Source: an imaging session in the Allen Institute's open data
# A visual cortex that patterns make quieter: suppression and a 5 Hz rhythm in upper V1 of a resting mouse

In this patch of primary visual cortex (V1), a blank grey screen kept more neurons busy than a bold moving pattern did, as long as the mouse was at rest. High-contrast stripes then lowered the activity of two cells in three, compared with the grey moment before, and raised it in about one in eight. If the mouse had been still for a minute or so, the stripes usually also set most of the population pulsing about five times a second. Neither effect erased the message: the cells still reported the direction of both strong and faint patterns almost without error.

The circuit also had a memory. A repeated orientation produced more activity than a new one, the opposite of ordinary adaptation. All of this comes from one hour in one mouse, and the mechanisms offered below are interpretations.

## The circuit and the experiment

Signals from the eye pass through the thalamus to layer 4 of V1, and from there to layers 2 and 3. Excitatory cells in these layers prefer edges of a particular orientation, often moving one way. Inhibitory cells hold them in check. Somatostatin cells respond well to large, strong patterns, while VIP cells, which are active during running, inhibit the somatostatin cells. A large pattern therefore brings both drive and suppression, and the animal's state shifts the balance.

The mouse, an adult male, expressed the fast calcium indicator jGCaMP8s in excitatory and inhibitory neurons alike. The indicator was tethered to ribosomes, which concentrates it in cell bodies. Two-photon imaging followed 1,536 cells in eight planes, each 400 µm wide, from 33 to 317 µm deep. That spans layer 1, layers 2/3 and probably the top of layer 4. Cell types cannot be told apart here, but most such neurons are excitatory. Activity is given as the percentage brightening of a cell above its baseline (ΔF/F).

There was no task or reward. The mouse watched 1,091 striped gratings, each drifting in one of eight directions for two seconds, with one second of grey between them. Two blocks varied contrast from 5 to 80% at a slow drift of 1 cycle per second (1 Hz). They alternated with two blocks that varied drift from 1 to 15 Hz at 80% contrast. Gratings of 80% contrast, at any drift rate, are called "strong" below. Six minutes of grey divided the session. The logged stimulus times ran one second late, and all timings here allow for that.

The mouse ran for 53% of the time, typically at 32 cm/s, and rested for stretches of up to several minutes. It saw 607 gratings while running and 432 at rest.

## Gratings take activity away

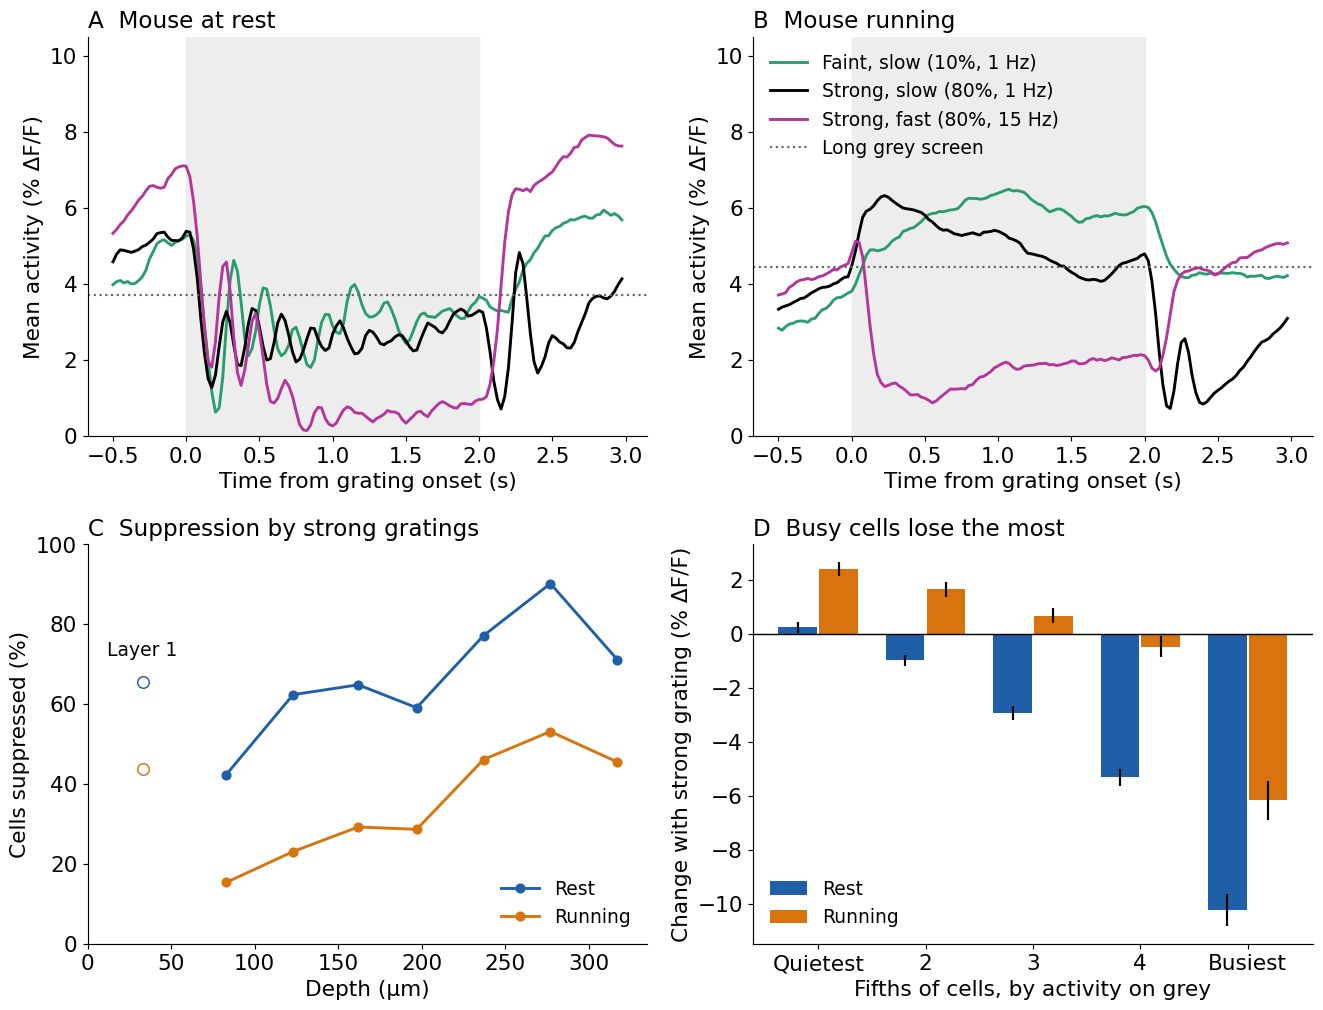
**1. At rest, suppression is the usual response, and it is greatest in the deeper planes.** Strong gratings lowered mean activity from 5.8 to 2.0% ΔF/F. Faster drift cut deeper, to 1.0% at 15 Hz against 2.5% at 1 Hz (panel A). The population fell on 90% of 241 strong trials. Averaged over directions, 67% of cells were significantly suppressed relative to the preceding grey gap, and 12% excited. During running the balance tipped the other way, with 34% suppressed and 44% excited. In the two deepest planes the resting fall was half complete about 90 ms after the grating appeared.

Some of this drop reflects a high starting point, because resting cells rebounded in the short gaps between gratings. Yet activity during strong gratings was also well below the 3.7% ΔF/F of the long grey period. Against that stricter baseline, 43% of cells were suppressed and 16% excited. Background light from surrounding tissue does not account for the drop. The original 67% became 76% with no background correction and 52% with the entire local background removed.

The share rose from 42% of cells at 83 µm to 90% at 277 µm, and was 71% in the deepest plane (panel C). Of the 32 cells in layer 1, where nearly all neurons are inhibitory, 66% were suppressed. Down to 277 µm, deeper cells were generally more active on grey, so they may simply have had more to lose.

One candidate mechanism is surround suppression, in which a pattern extending beyond a cell's receptive field reduces its firing. Most mouse V1 neurons respond less to large stimuli than to smaller ones, more so at high contrast (Ayaz and colleagues, 2013). Pushing cells below their grey-screen level would be a stronger form of that effect. The gratings here were presumably large, but size was not varied, and local inhibition cannot be separated from a loss of thalamic input.

**2. Running lifts the suppression by slow gratings, but not by fast ones.** A slow grating of 10% contrast lowered activity from 4.7 to 3.0% ΔF/F at rest. During running it raised activity from 3.3 to 5.9% (panel B). Part of that rise was recovery from the previous grating, since activity reached 5.1% on occasional blank trials. Well-tuned cells gained much more. Their preferred direction raised them by 17 percentage points during running and 7 at rest, on trials separate from those that defined the preference.

Even during running, more contrast did not mean more activity. The population reached 6.1% ΔF/F at 20% contrast and only 4.2% at 80%. About a third of cells (34%) were more active for the two lowest contrasts than for the two highest, and 30% showed the reverse. Fast drift overcame the effect of running altogether. A 15 Hz grating cut activity from 4.3 to 1.7% ΔF/F and suppressed 54% of cells.

Running is known to weaken surround suppression (Ayaz and colleagues, 2013). VIP cells and many layer 2/3 excitatory cells favour low contrast, whereas somatostatin cells favour high contrast (Millman and colleagues, 2020). Release from inhibition may thus contribute, though running can also strengthen somatostatin responses to large patterns (Dipoppa and colleagues, 2018). Here running added most at 20% contrast and least at 5%. Fast gratings may still recruit the suppressive pathway while moving too quickly to excite most cells. Running and arousal cannot be separated in this session.

**3. The grey screen has its own busy cells, and gratings hand activity to others.** The busiest fifth of the population during the long grey period supplied 54% of its total signal. These 307 "grey-active" cells made up 8% of neurons at 83 µm and 37% at 277 µm, or 11% and 22% if activity is scaled to brightness that includes the background. Membership shifted with state: only about half of the busiest cells at rest were also among the busiest during running.

During running, strong gratings pushed the grey-active cells down from 11.2 to 5.0% ΔF/F, while the remaining cells rose from 2.5 to 3.5% (panel D). A nearly unchanged average concealed an exchange of active cells. The exchange needed drift of 4 Hz or less, since faster gratings lowered both groups. At rest both groups ended at 2.0%, although the grey-active cells had started about three times higher.

These cells are too numerous to be only VIP cells, which strong gratings are known to suppress. Nor are they indifferent to pattern. Direction explained over a tenth of the response variance in 55% of them, against 65% of the others, though both shares depend on how background light is removed. Many are probably ordinary excitatory cells that sit close to threshold.

Large single events were sparse throughout. The median cell produced 4.6 clear calcium transients a minute, and the middle 80% of cells ranged from 1 to 10. A typical transient reached 34% ΔF/F and lasted half a second or less at half height. Only 10% of cells at rest, and 14% during running, produced one during a given strong grating. At rest their rate fell from 5.0 a minute on the long grey screen to 3.7 during strong gratings. That is a smaller fall than in mean activity, so much of what gratings remove may be low-level firing.

Activity on grey bore only a faint imprint of tuning. At rest, cells preferring the same direction had a correlation of 0.045, against 0.038 for cells with perpendicular preferences. Pairwise coupling on grey resembled the cells' shared trial-to-trial fluctuations during gratings (r = 0.24 at rest, 0.28 running) far more than their similarity of tuning (r = 0.04). Common inputs unrelated to direction probably dominate the unstimulated circuit.

## Resting cortex rings when it sees

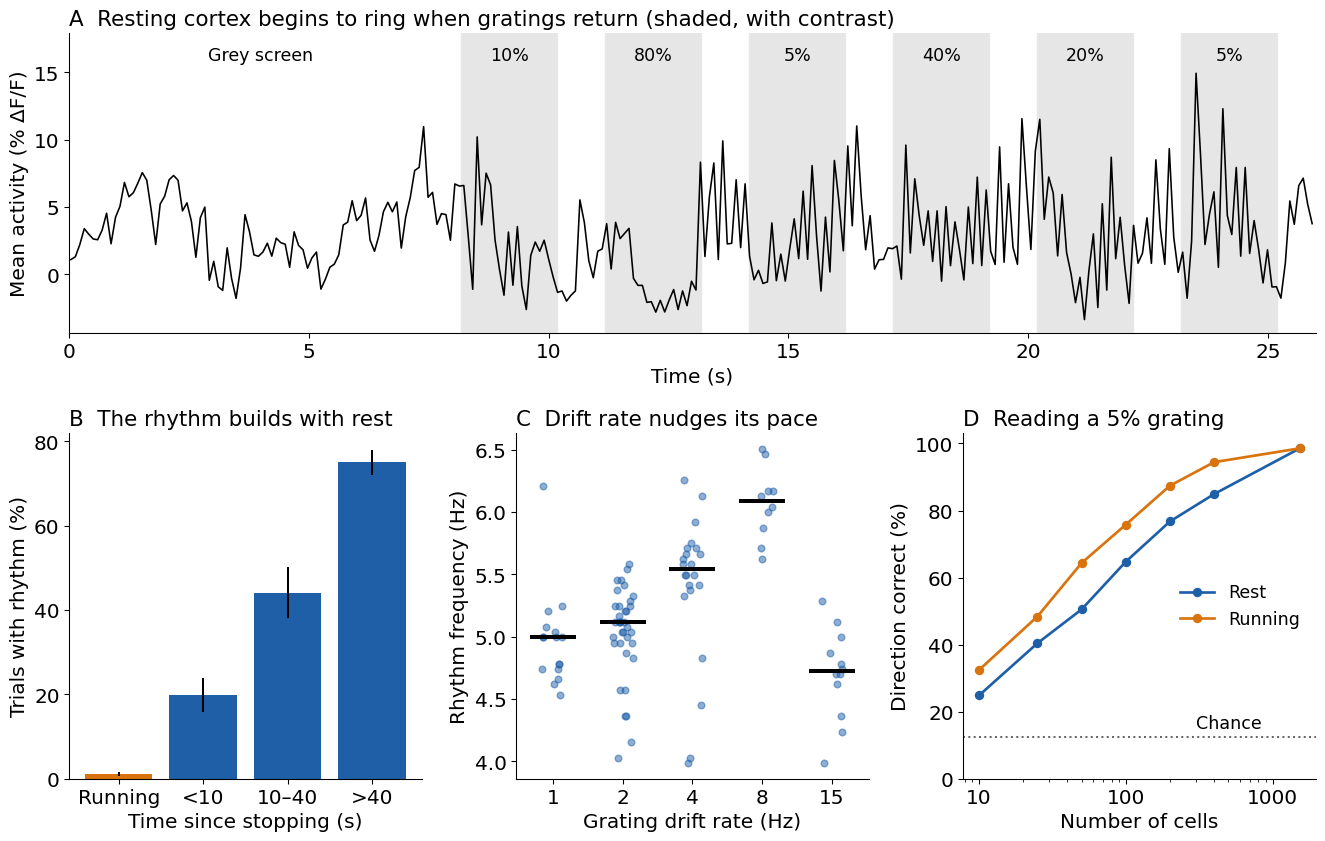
**4. Gratings evoke a 5 Hz rhythm that becomes more likely the longer the mouse rests.** On 51% of resting grating trials, the population oscillated clearly, at a median of 4.9 Hz. This happened on 1% of running trials, leaving aside 4 Hz gratings, whose own flicker can mimic the rhythm. Rest alone was not enough: only 2 of 73 comparable stretches of the long grey period qualified. When gratings returned, with the mouse still motionless, 11 of the first 15 set the cortex ringing (panel A). Ringing also often filled the grey second after a strong, slow grating.

For gratings of at least 10% contrast, the rhythm appeared on 20% of trials within ten seconds of stopping. It appeared on 44% between 10 and 40 seconds, and on 75% after that, a figure drawn mostly from three long rests (panel B). The trend held within each of the four blocks. Suppression followed a different clock. It was already at full strength in the first ten seconds of rest, and was no weaker on trials without the rhythm. Rest therefore seems to involve at least two changes, a quick shift toward suppression and a slower readiness to oscillate.

Little contrast was needed. With slow gratings, the rhythm appeared on 21% of resting trials at 5% contrast, 55% at 10%, and about two-thirds at every higher contrast. Fast gratings of 8 or 15 Hz evoked it on only about a quarter. Its pace was largely the circuit's own, though the stimulus nudged it (panel C). Drift rates of 1, 2, 4 and 8 Hz gave rhythms of 5.0, 5.1, 5.5 and 6.1 Hz. At 15 Hz it fell back to 4.7 Hz. The two fastest estimates rest on only 10 and 12 trials. Each plane was imaged only about 11 times a second, so these frequencies rely on the planes being imaged in turn.

The rhythm was widely shared. With the entire local background removed, 69% of cells still followed it in phase and under 1% in opposite phase. Brain movement should brighten some cells while dimming others, so it is an unlikely cause. The wheel was also essentially motionless on these trials.

Visually evoked 3–5 Hz oscillations are known from voltage recordings in mouse V1 (Einstein and colleagues, 2017). They have been tied to the loop between thalamus and cortex (Nestvogel and McCormick, 2022), although their origin is debated. A plausible account is that arousal ebbs over tens of seconds, until thalamic cells answer each wave of inhibition with a rebound burst. Moderately fast drift might bring each burst forward, while 15 Hz is too fast to do so. Familiar stimuli also promote 5 Hz oscillations (Gao and colleagues, 2021), but one session cannot test the role of experience.

**5. The quiet, ringing population still signals direction.** At rest, the pattern across cells identified which of eight directions a strong grating moved in on 98% of held-out trials. Only the most suppressive drift, 15 Hz, lowered this, to 85%. A 5% grating left mean resting activity unchanged, at 4.3% ΔF/F before and 4.2% during. Yet its direction was identified on up to 99% of trials, the same as during running. Chance is 12.5%, and activity just before the grating performed at about that level.

Running did help small groups of cells (panel D). One hundred random cells identified the 5% grating's direction on 76% of running trials and 65% of resting trials. Resting cortex needed about twice as many cells to match running cortex. The code itself changed little: a readout learned in one state scored 90% on these faint gratings in the other.

The rhythm did no measurable harm, although earlier work found that such oscillations reduce responsiveness. For slow gratings of at least 20% contrast, groups of 50 cells scored 87% on rhythmic trials and 80% on other resting trials. The probable reason is that the rhythm moves cells together, whereas direction is carried by differences between them. This describes information available over two seconds. It does not show what the mouse perceived.

## What one grating leaves for the next

**6. Slow gratings leave a lull, and fast ones a quick recovery.** One might expect the deepest suppression to take longest to wear off. The grey-active cells did the opposite. During running, gratings of 8 or 15 Hz held them at 2.0% ΔF/F, yet they recovered to 9.1% within about half a second of the grating's end. In the same blocks, a strong 1 Hz grating held them at 8.8%, and they fell to 5.9% after it ended. At rest the gap was wider, with 12.1% after fast gratings and 4.7% after slow ones.

That fall after a slow grating was mostly a loss of drive. Any one direction excited about a quarter of the grey-active cells, and these dropped from 20 to 8% ΔF/F when it ended. The real lull lay in the other three-quarters, which the grating had suppressed to 4.4%. They dipped briefly at its end and still averaged 4.4% over the next half second. After fast gratings, the same cells climbed from 0.7 to 8.4% in that time.

The lull grew with contrast. Just before the next grating, the running population was 2.8 percentage points lower after an 80% grating than after a 5% one. Once that next grating was on, the difference was only 0.3 points.

A sluggish indicator cannot explain the lull, since the same cells recover quickly after fast gratings. One guess is that slow stripes adapt each patch of retina long enough to leave a brief afterimage, which keeps the suppression going. Fast stripes would average out and leave none. Lingering cortical inhibition is another possibility.

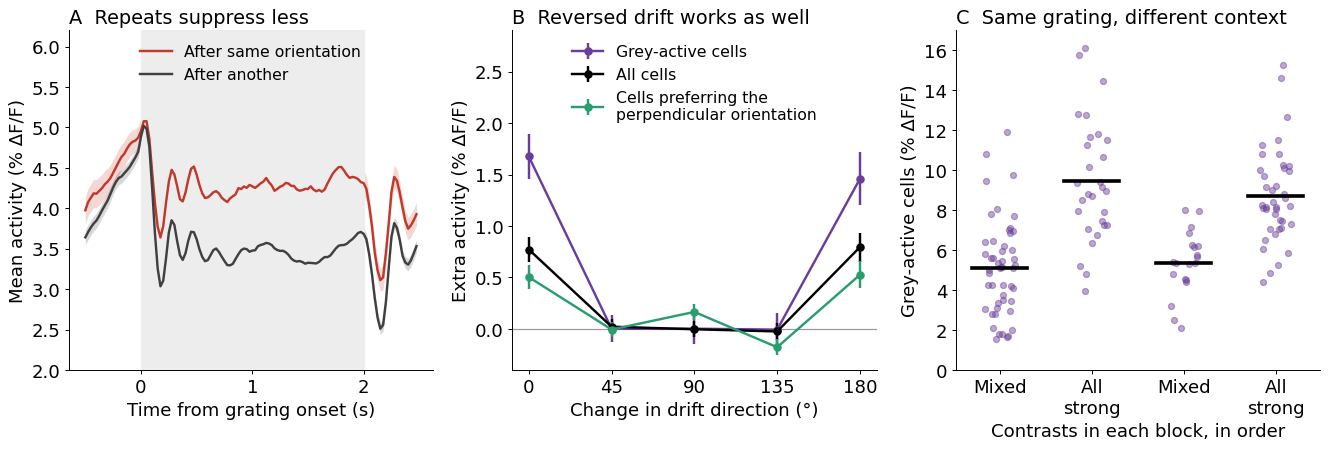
**7. Repeating an orientation raises activity.** Adaptation usually means a smaller response to a repeated stimulus. Here, mean activity fell less when the previous grating had the same orientation, to 4.3% ΔF/F against 3.5% when it did not (panel A). This 23% gain compares 250 repeats with 761 other trials, allowing for stimulus and running state. It appeared in all four blocks, both at rest and during running. The cells that each grating drove best gained 16%, where shuffled trial orders gave about 4% either way.

The memory was narrow and brief. Stripes of the same orientation worked equally well when their drift was reversed, but a 45° turn abolished the benefit (panel B). The grating two trials back had no detectable effect. The benefit itself was broadly distributed, and grey-active cells gained twice as much as the average cell.

Leftover calcium is the obvious rival explanation, and it may contribute in the best-driven cells. Those that had been silent on the previous trial gained only an uncertain 5%. But the population as a whole started from nearly the same level on repeats and non-repeats, and the gap persisted to the end of the grating. Most tellingly, cells preferring the perpendicular orientation started lower on repeats and still ended higher, at 2.3 against 1.8% ΔF/F.

One reading is that a suppressive pathway adapts. Its inputs would be selective for orientation but not direction, and its output would reach cells of every preference. In monkey V1, adaptation to large gratings can likewise enhance responses, an effect attributed to weakened surround suppression (Wissig and Kohn, 2012). But the gain here did not track the amount of suppression. It was 1.1 percentage points for 5% gratings, which caused no net suppression. A faint previous grating of 5 or 10% also worked nearly as well as a strong one, adding 0.7 points against 0.9. A lingering boost to excitation therefore fits too.

The wider context mattered as well (panel C). The identical strong 1 Hz grating appeared in every block. During running it held grey-active cells at 5.1 and 5.4% ΔF/F in the mixed-contrast blocks, but at 9.5 and 8.7% in the blocks where every grating was strong. The alternation rules out a steady change over the session, and running speeds were similar. Constant high contrast may weaken suppression. Equally, ordinary adaptation may weaken the drive from slow drift, which made up every grating in the mixed blocks but only one in five in the others.

## What this circuit seems to do

These upper layers are already active before a pattern arrives. At rest, a strong grating suppresses much of that ongoing activity and lifts a small, tuned set of cells above it. Running, drift rate and the previous stimulus determine how much activity remains, so the total is a poor guide to how much the cortex knows about the screen. The identity of the active cells is a far steadier signal, and it survives even when the resting network rises and falls together five times a second.

